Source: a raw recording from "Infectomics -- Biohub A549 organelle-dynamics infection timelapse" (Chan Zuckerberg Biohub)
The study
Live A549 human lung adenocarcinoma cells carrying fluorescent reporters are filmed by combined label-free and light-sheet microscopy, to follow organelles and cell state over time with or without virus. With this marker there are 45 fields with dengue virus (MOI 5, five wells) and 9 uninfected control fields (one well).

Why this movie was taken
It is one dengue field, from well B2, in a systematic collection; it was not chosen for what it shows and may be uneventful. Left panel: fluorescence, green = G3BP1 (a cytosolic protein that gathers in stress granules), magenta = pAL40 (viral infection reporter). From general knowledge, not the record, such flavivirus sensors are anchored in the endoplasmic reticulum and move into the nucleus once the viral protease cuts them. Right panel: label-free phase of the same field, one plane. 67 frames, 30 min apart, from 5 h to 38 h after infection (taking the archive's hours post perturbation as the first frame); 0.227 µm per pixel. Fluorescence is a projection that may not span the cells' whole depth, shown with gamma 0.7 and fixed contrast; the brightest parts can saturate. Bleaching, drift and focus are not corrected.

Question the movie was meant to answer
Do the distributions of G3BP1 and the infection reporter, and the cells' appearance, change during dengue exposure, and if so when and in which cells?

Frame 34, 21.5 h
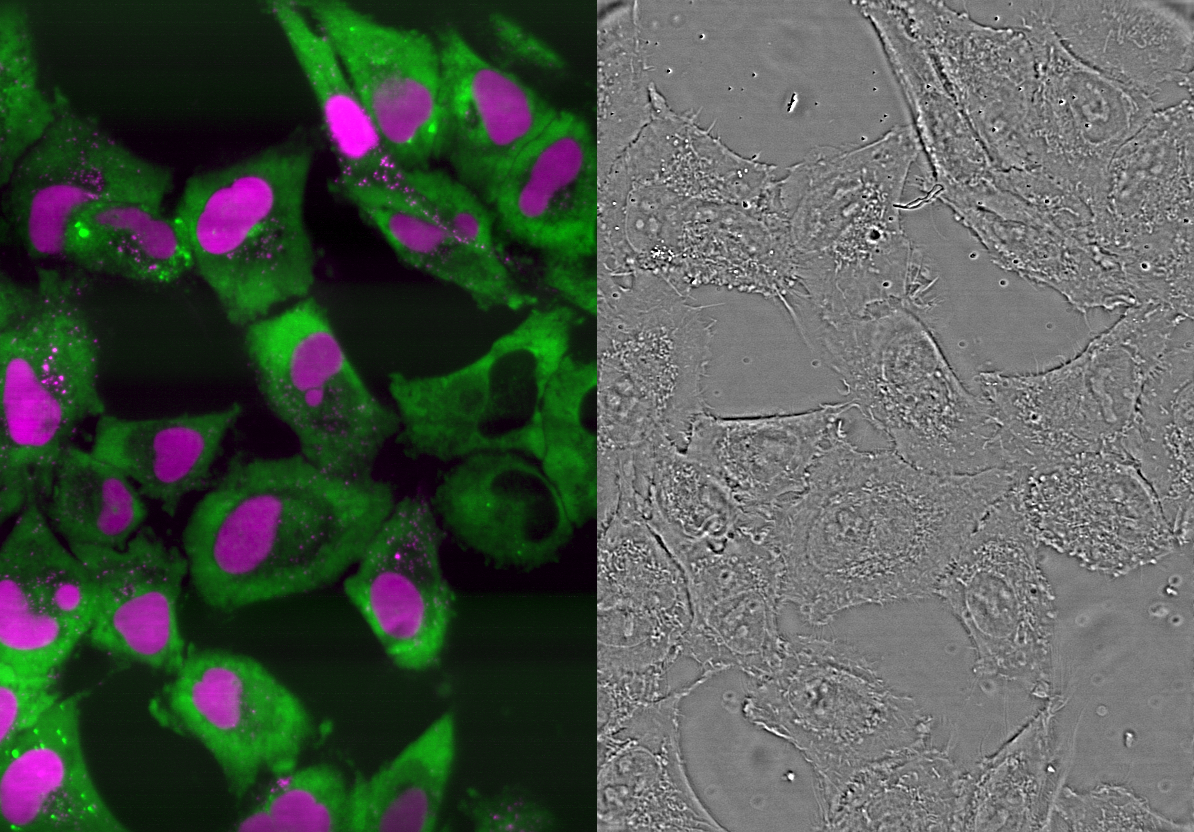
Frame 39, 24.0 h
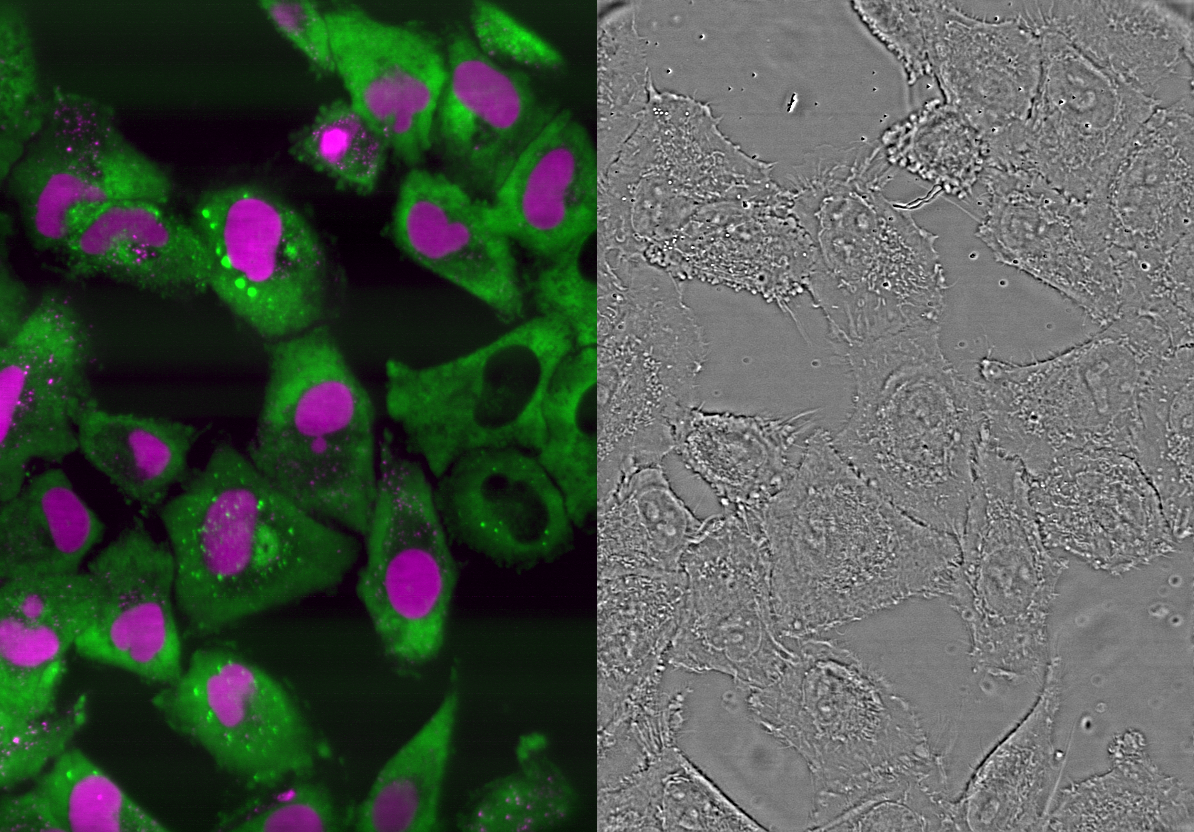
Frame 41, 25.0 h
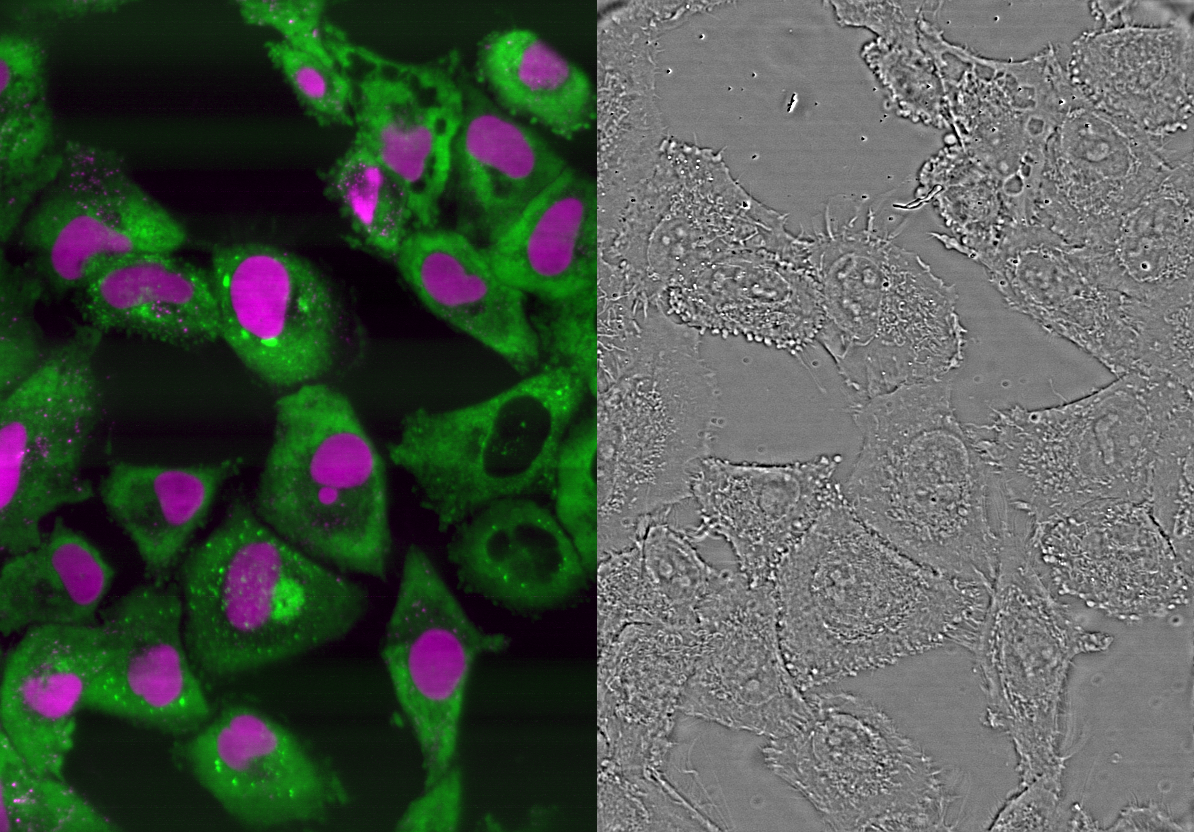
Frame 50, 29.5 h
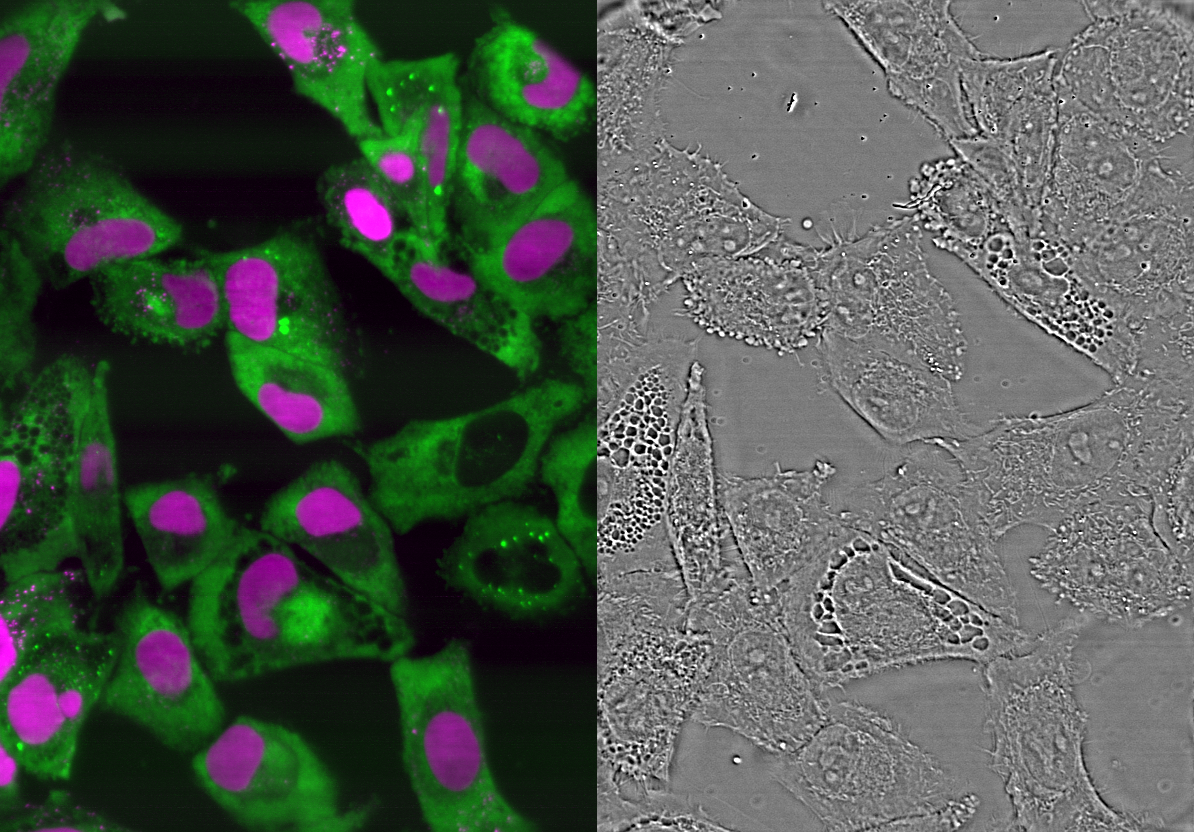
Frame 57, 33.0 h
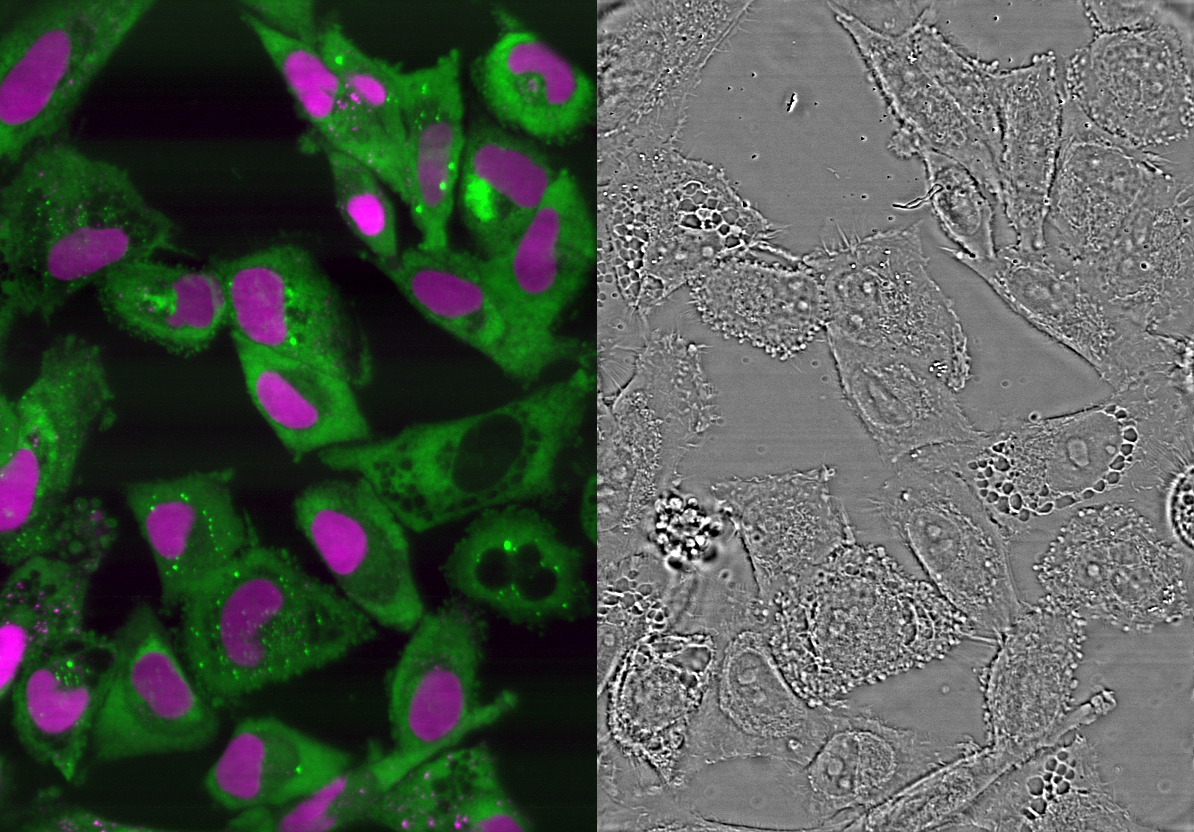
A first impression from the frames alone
A juxtanuclear G3BP1 body that forms in a G3BP1-poor zone, bends the nucleus, then gives way to small granules in the same place. Frames: at 22.5 h the nucleus is already kidney-shaped around a rounded, G3BP1-poor zone. A faint G3BP1 ring appears there by 23.5 h and becomes a dense body with dark pockets at 24.5-26.5 h. It persists after the small granules fade (27.5-28.5 h), loosens at 29.5-31 h and is gone at 32 h. By 33-36 h many small granules sit in the same hollow. The notes describe the patch but not the clear zone before it or the granules that later occupy its site. Established: dengue remodels perinuclear ER, and G3BP1 can bind dengue RNA. Inference: one perinuclear compartment first excludes G3BP1, then recruits it, then releases it as granules. This could be a virus-induced membrane zone, the centrosome/Golgi region or an aggresome, and it need not be a stress granule.

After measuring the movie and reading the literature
Perinuclear G3BP1 body replaced by granules, three cells
In three dengue-exposed lung cells, out of seven followed over time, a large body of the stress-granule protein G3BP1 beside the nucleus vanished and small granules appeared in the same place; whether the virus causes this, and whether the body itself turns into the granules, is untested.

What could not be tested comes first. No viral RNA, ER or centrosome marker, z-stack or fast imaging exists here, and the controls opened are two fields of one well. Viral cause, compartment identity and conversion of body into granules are therefore inference.

A large dengue-exposed cell in well B2 carries a real G3BP1 body beside its nucleus. At 21.5-22.5 h its site holds about 0.6 of the cytoplasmic G3BP1. At 23.5 h granules appear, mostly outside the zone. From 24 h G3BP1 fills the zone, reaching at least 6 times the cytoplasm by 26 h. Granules and body coexist for about 3 h, so they are not mutually exclusive; the granules then fade and the body stays. Between 31.5 and 32.0 h the body vanishes and fine granules occupy its place in that very frame.

Corrections to the first reading: loss is abrupt in this cell, the apparent loosening being vacuoles entering the zone; the granules start at loss, not an hour later; the nucleus is barely indented beforehand, more so during, and still indented after, so 'bends the nucleus' is only a correlation. Vacuoles around the body from 29 h were missed.

Replacement by granules was seen in 3 of 7 body-bearing cells followed, all picked by eye: this one, a binucleate A2 cell and a B1 cell. Four did not do it. The prior clear zone was measured in one of the three and is visible in B1; the A2 site was already bright, and its body declined for 1.5 h before the granules. Another B2 cell keeps a clear zone and bent nucleus to the end without filling. Bodies occur in all four dengue movies and in neither uninfected movie. Losses cluster at 31.5-32.5 h, so a plate-level cue is possible.

Could the projection make this? It could exaggerate contrast through thickness or depth, and window signal drops 24% at the loss. It does not easily make a body 4-6 times brighter, formed 5 h before the vacuoles, with unremarkable phase, that becomes discrete granules. Saturation clips only the peak.

The nearest opened paper shows Zika concentrating ER in perinuclear replication compartments; others place G3BP1 in Zika replication fractions and report sporadic dengue granules. The record has no paper. Recruitment of G3BP1 to viral sites is known in kind; its gathering and replacement by granules at one site in live dengue-exposed cells was not found in print. Tests: dsRNA, NS3, eIF3 and pericentrin staining, z-stacks, and imaging every minute through the loss.

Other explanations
1. Aggresome-like or centrosome/vimentin-centred inclusion. For: round, central, dark core, indented nucleus, nearby vacuoles. Against: in the main cell the G3BP1 excess disperses within one frame, unlike a persistent aggresome (inference). About 25%.
2. Thickened or squeezed cytoplasm seen in projection. For: vacuoles coexist; window total falls 24% at the loss. Against: the body forms 5 h before the vacuoles; it is 4-6x brighter than the same cell's cytoplasm; phase at the site is unremarkable at 24-28 h; absent from the controls. About 10% as main cause; it may inflate the contrast. Only a z-stack would settle it.
3. One large compact or fused stress granule. For: granules precede it by 30 min and coexist with it. Against: persists after they vanish. About 15%.
4. Plate-wide event setting the timing of loss. For: three losses within about 1 h. Against: other bodies persist. About 20% as a contributor to timing.
5. Image artefact (saturation, focus, bleed-through). Saturation clips the peak only; magenta is low in the body; bodies recur in four wells. Under 3%.
6. Reporter overexpression exaggerating condensation: untestable; controls show no bodies.

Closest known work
Nearest opened: PMC10754076 (passages): live Zika-infected cells; ER converges into dense perinuclear main replication compartments with NS proteins and dsRNA. Same: site and gradual gathering. Differs: ER marker; no G3BP1 in the passages read; no replacement by granules. Left as new: G3BP1 gathering at such a site in live dengue-exposed cells, and granules replacing it in 3 cells.
- PMC6613768 (passages): G3BP1 in Zika replication-complex fractions and with E protein in fixed Huh7. Same: G3BP1 at viral compartments. Differs: fixed cells, Zika, no time course.
- PMC5225315 (passages): no granules in fixed dengue-infected Huh7; cites earlier 'few sporadically oscillating' granules. Same: transient granules. Differs: no juxtanuclear body in the passages read.
- PMC13387004 (passages): HCV; delayed G3BP1 recruitment to lipid droplets by phase separation, coexisting with stress granules. Same: two G3BP1 structures in one cell. Differs: HCV, droplet rings.
- PMC13336449 (passages): Zika/dengue sfRNA condensates contain G3BP1; juxtanuclear sfRNA signal masked from analysis. Lead only.
- PMC4081823 (abstract): dengue sfRNA targets G3BP1.
- PMC12282152 (abstract): arterivirus recruits G3BP1 to replication sites without bona fide granules.
- PMC3447744 (abstract): cytomegalovirus kidney-shaped nucleus; a shape analogue.

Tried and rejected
- Mutual exclusion of body and granules: rejected; they coexist at 24-27 h in the main cell.
- Automated bright-region tracker (a check gave no output; a check worked): tracks of >=4 frames were 21, 29, 23, 19 in dengue movies, 7 and 4 in controls. Crops show many dengue hits are thick cell ends, so these are not body counts. None of the 11 control hits is a juxtanuclear body by eye, not blinded. The tracker does find the main body.
- Spot count as a sign of a synchronous switch: no common step at 31.5-32.5 h; it also rises in one control, so it is not a granule count. In crops, some spots at 29-31.5 h are vacuole edges.
- 'Loosening' at 29.5-31 h: mostly vacuoles entering the zone; contrast stays 5.4-6.4x to 31.5 h.
- A check uses another cytoplasm reference and gives higher ratios (up to 10x in the main cell) and does not reproduce the after-loss value (1.9x against 1.2x). Its B1 ratios swing (7.2x at 28.5, 2.6x at 30.5, 4.8x at 32.0 h) because vacuoles and neighbours enter the reference, so B1 abruptness rests on the images (which skips frames 53 and 55).
- Not measured: clear zones in controls; the share of all cells with bodies; reporter state of each body-bearing cell. Well B3 and the other controls were not opened (limit of five).

